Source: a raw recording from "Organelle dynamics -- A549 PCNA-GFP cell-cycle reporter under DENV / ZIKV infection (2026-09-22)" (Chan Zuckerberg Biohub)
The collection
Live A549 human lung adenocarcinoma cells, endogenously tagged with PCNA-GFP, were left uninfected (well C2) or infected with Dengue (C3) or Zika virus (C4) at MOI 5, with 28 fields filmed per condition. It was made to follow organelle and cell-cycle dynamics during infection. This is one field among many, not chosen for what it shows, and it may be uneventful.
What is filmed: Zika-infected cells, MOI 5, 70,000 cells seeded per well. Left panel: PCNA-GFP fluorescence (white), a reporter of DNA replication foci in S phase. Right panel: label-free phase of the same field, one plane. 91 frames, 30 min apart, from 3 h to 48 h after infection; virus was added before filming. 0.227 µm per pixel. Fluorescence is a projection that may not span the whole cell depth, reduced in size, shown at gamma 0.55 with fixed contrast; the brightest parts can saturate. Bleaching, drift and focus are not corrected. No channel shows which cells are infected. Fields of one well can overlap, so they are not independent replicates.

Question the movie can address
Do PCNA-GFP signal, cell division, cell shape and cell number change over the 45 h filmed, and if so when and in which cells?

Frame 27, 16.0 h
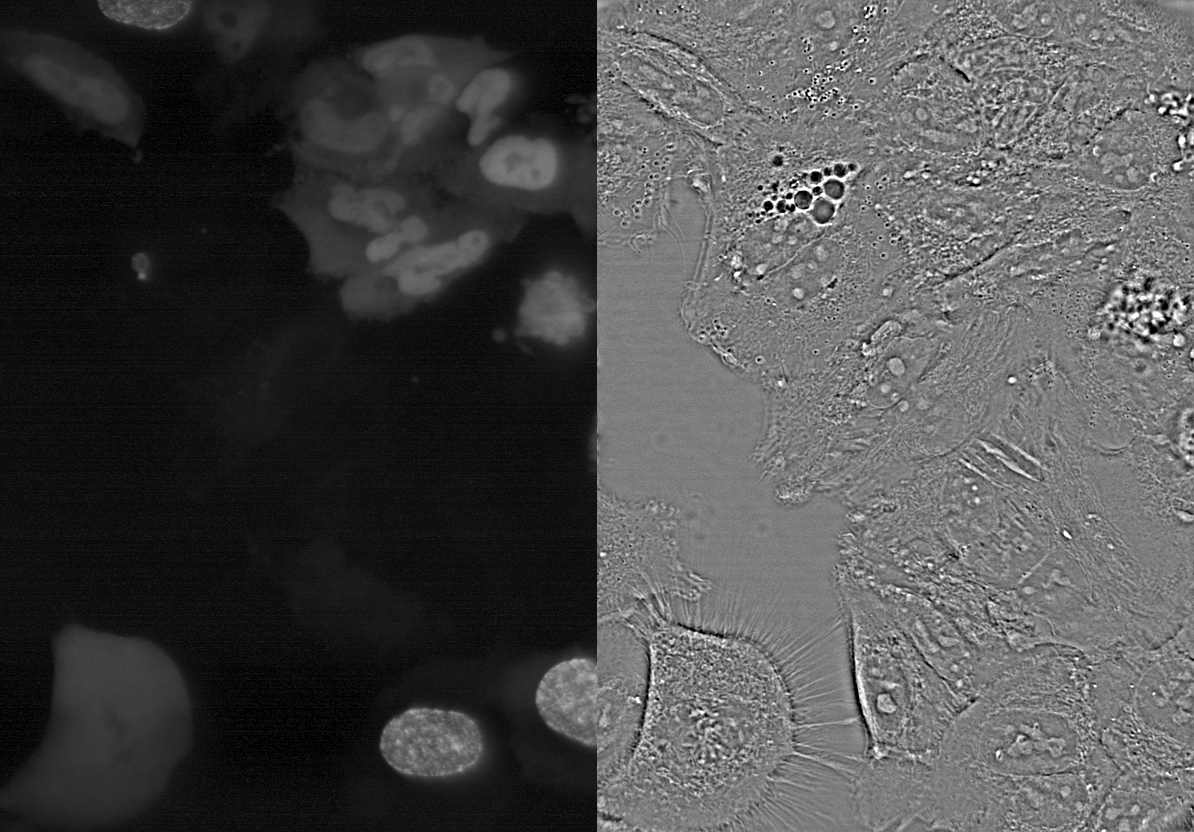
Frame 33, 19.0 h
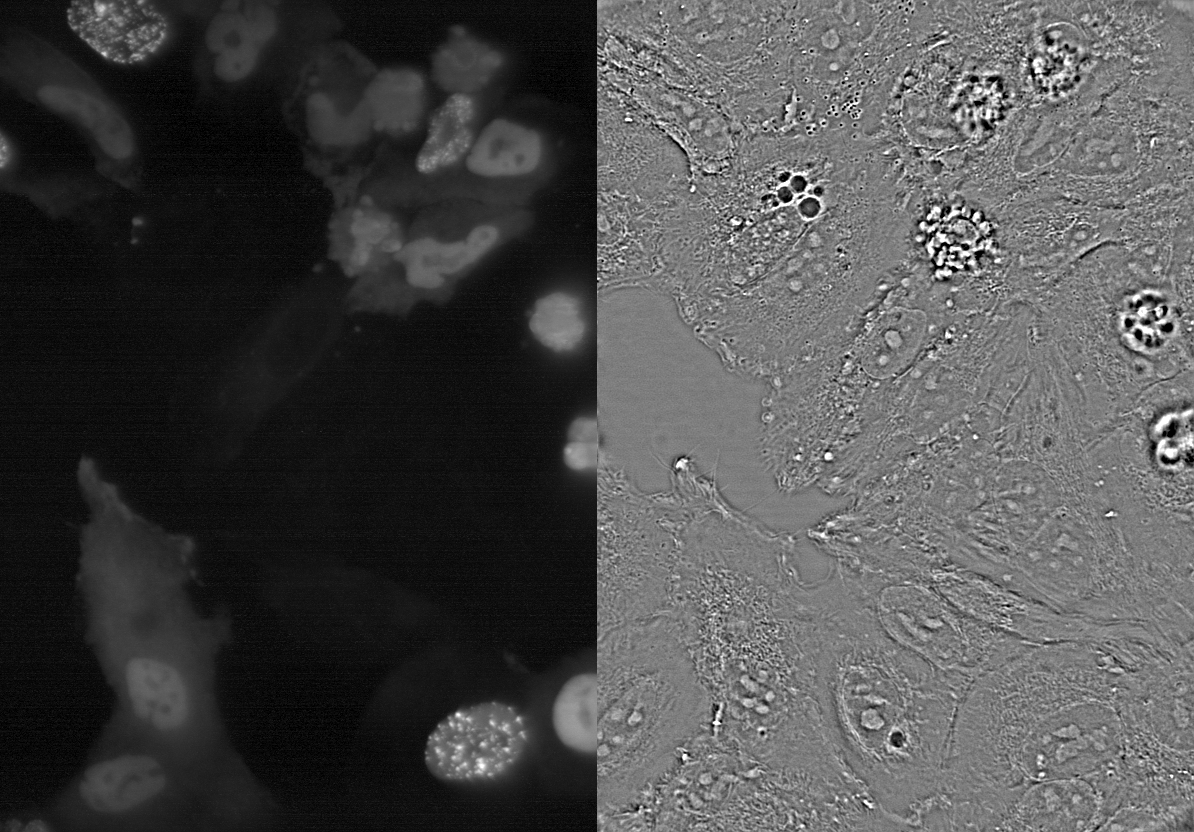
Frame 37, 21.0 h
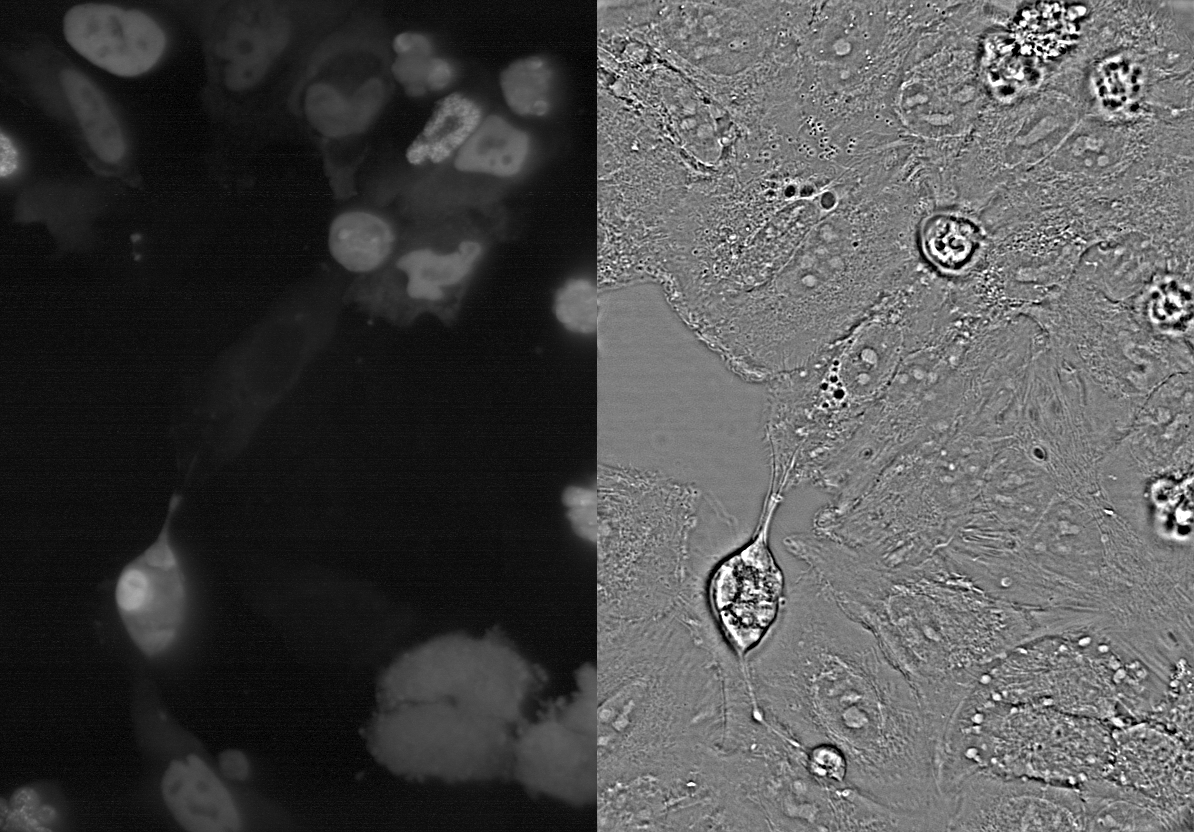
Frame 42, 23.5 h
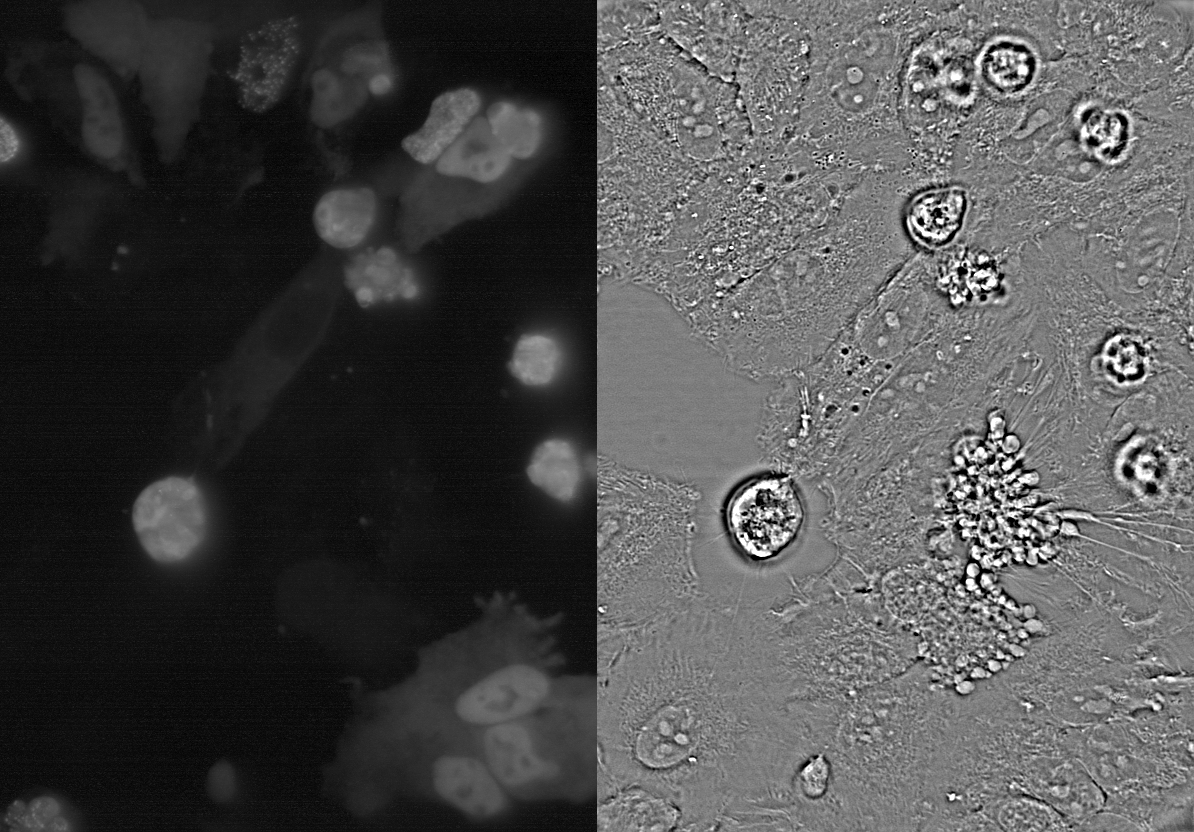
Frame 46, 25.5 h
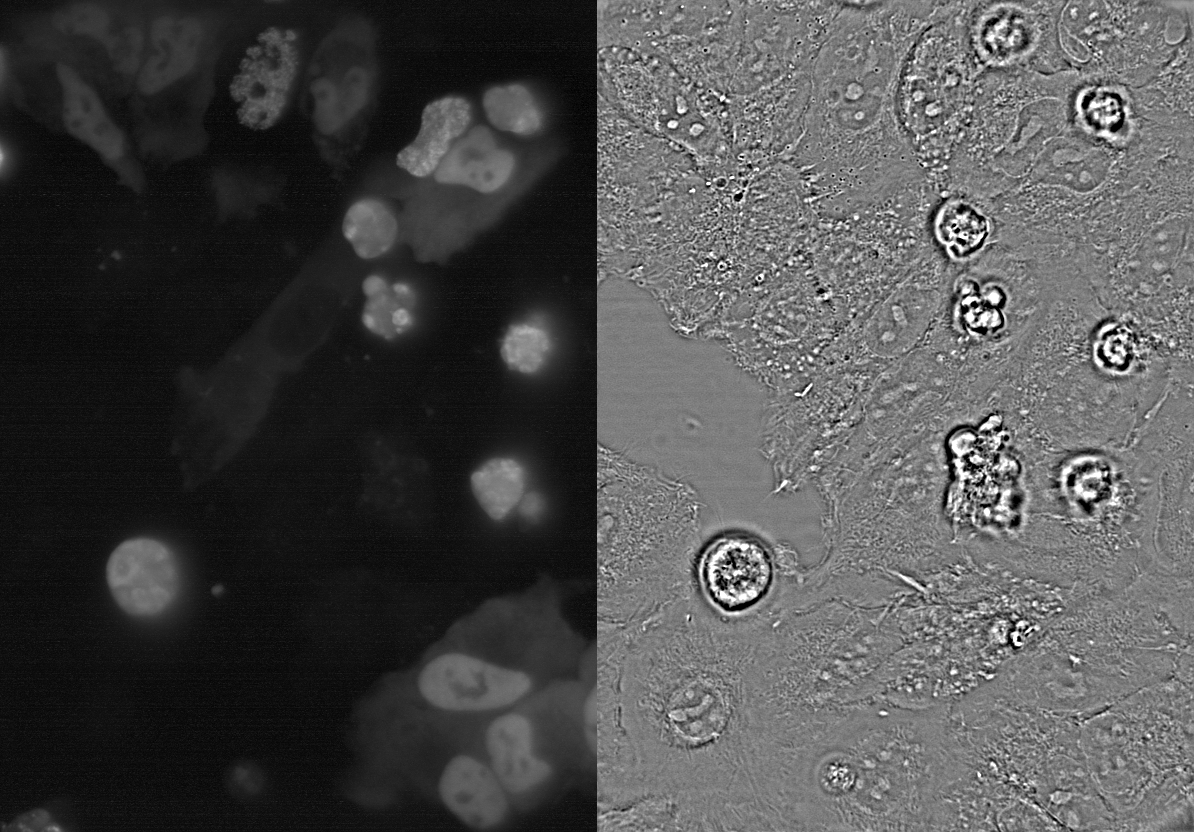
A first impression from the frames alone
Time from apoptotic collapse to membrane failure seems to shorten sharply during the film. Bodies that collapsed before about 24 h stay refractile and keep PCNA for a long time. The first cluster death lasts from about 15.5 h to 27.5 h, the first ruffled cell from 18.5 h to 33.5 h, the second from 23.0 h to 45.0 h, and the former spindle cell from about 19.5-22.5 h to 45.0 h. Most cells collapsing after about 26 h lose refractility or soluble PCNA quickly: 2-5 h for the upper and untagged cells at 26.5-27.5 h, about 3.5 h for the lobed cell, about 5-6 h for the paired spheres, about 1 h for the lower daughter at 40.5 h, and 2-3 h for two granular cells at 41-42.5 h. The notes give each event but not the trend. A switch from contained apoptosis to a faster lytic programme (for example gasdermin E cleavage, necroptosis or viral membrane damage) could explain it. ATP depletion, medium ageing or a difference between tagged and untagged cells could also. Long-lived late bodies would be cut off by the end of the film, so survival analysis is needed.

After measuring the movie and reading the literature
Later-dying tagged cells leak sooner, one field
In one film of Zika-exposed lung cells, four of six tagged bodies from later deaths leaked within about 1-4 hours whereas none of seven earlier ones did within 7 hours, but two of the late ones left the view intact, untagged neighbours showed no such change, and two other Zika fields did not repeat it.

When a cultured cell dies by apoptosis and nothing eats it, it blebs, shrinks into a bright compact ball and, hours later, leaks. The first reader proposed that this last delay shortens sharply as Zika exposure proceeds.

What counts against it comes first. Untagged cells in the same field did not change: two early deaths took 6 and 5.5 h and the late median was 4.75 h. In two other Zika fields the lag did not shorten (5 h early, n=3; 6.75 h late, n=12), though they hold only one early tagged death. The Dengue field showed no significant trend, with one body intact beyond 25 h and a late one at 12 h. Uninfected fields gave no dead bodies to time. Rechecking also found two late tagged bodies that I had missed; both left the view intact, after about 3 and 5.5 h.

What remains is a contrast among 13 tagged bodies in one field. I followed several by ring contrast and retained PCNA-GFP, the rest by eye on strips. Five that collapsed between 15.5 and 23 h kept their integrity for about 12, 12, 15, 22 and 26 h, and two left intact after 7 and 8.5 h. Of six from later deaths, four failed in 3.5, 2.5, 3 and 1 h. Thus 0 of 7 early and 4 of 6 late had failed by 7 h (exact log-rank p=0.010), but three missed long-lived late bodies would erase it (p=0.22), and within the single cluster the comparison gives p=0.067. Counting is single-reader and unblinded, and sisters are not independent.

The film's end does not create the contrast. Bodies leaving the view could bias it. A single phase plane and a partial-depth projection can dim a drifting body, although phase and GFP fall together and stay down in A, E, F and L. No duplicated frames, saturation or intensity step was found.

The most likely account is ordinary, very wide variation in the time to secondary necrosis, patterned by a few tagged groups. Some late cells swell and shed clear balloons, as a gasdermin E-like ending would. Zika-driven gasdermin E cleavage and lytic death in A549 are published (PMC9381041), as is ballooning after blebbing (PMC5216131). With no dye, caspase or virus marker, rupture, pathway and infection are untested. The record reports none of this, and my searches found no paper plotting this lag against infection time. A blinded census of all 28 Zika fields, with tag status and exits recorded, plus an impermeant dye, would decide.

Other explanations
(1) Gasdermin E-type lytic ending, commoner later (about 12%). For: several late cells blebbed, rounded, swelled and shed clear balloons (paired untagged spheres f63-75; Zika 0119 f61-71; Zika 0035 f76-90; Dengue f67-80), a form reported for Zika (PMC9381041). Against: early untagged lags were already short (2 of 2), late compact bodies stay intact; not tested, needs gasdermin E or caspase inhibition. (2) Tagged/untagged composition (about 9%): explains part of the pooled trend (early tagged 15 h vs early untagged 5.5 h, z=3.1), but not the fall within tagged cells. (3) Medium ageing or ATP depletion (about 5%): same well, same clock time, two fields without shortening. (4) Image artefact (about 4%): the phase view is one plane and the fluorescence projection may miss depth, so a body drifting up can dim; K1 settles against a living tagged cell before its ring fades, so its lag is the least secure. Against: phase and PCNA drop together and stay down in A, E, F and L. (5) End-of-film censoring: not the cause in this field, since failures were counted within 7 h. Bodies leaving the view are a bias: 2 early and 2 late.

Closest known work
Nearest: PMC9381041 (opened by passages): Zika infection of A549 gives GSDME cleavage, LDH release and pyroptotic morphology at 72 h; in JEG-3, ballooning, and LDH release that rises with time and is reduced by GSDME knockout. Same virus, cell line and balloon form; bulk or endpoint, with no per-cell collapse-to-lysis lag in the passages read. What would be left as new is only a change of that lag with time of death, which is not established here. PMC5216131 (opened by passages): caspase-3 cleaves DFNA5/GSDME and takes blebbing cells to ballooning secondary necrosis, including after VSV; its time-lapse is of etoposide-treated macrophages. PMC6912272 (opened by passages): Zika delays apoptosis onset in A549; onset, not the interval from collapse to lysis. PMC12697764 (opened, my terms matched nothing): abstract says secondary necrosis can occur without GSDME. PMC12401683 (abstract only): NINJ1 and apoptotic bodies. PMC4116530 (abstract only): measles virus shifting lung cancer cells to ATP-depletion necrosis.

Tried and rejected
Automatic refractile-blob tracking for an unbiased census: fragmented and swapped tracks, and picked up living-cell texture in uninfected fields, so not used. Uninfected wells as a control for lag: nothing to time. My first statement that all late tagged cells failed by 7 h: withdrawn after two omitted late tagged bodies were measured. Reader's long early lags (15.5-27.5, 18.5-33.5, 23-45, 19.5-45 h): hold. Reader's pooling of tagged with untagged cells: rejected. Tests that could not be run: impermeant dye, caspase reporter, inhibitors, infection marker, full 28-field blinded census. Near-simultaneous loss of A with B (f50-52) and F with G (f85-86) noted, not tested.

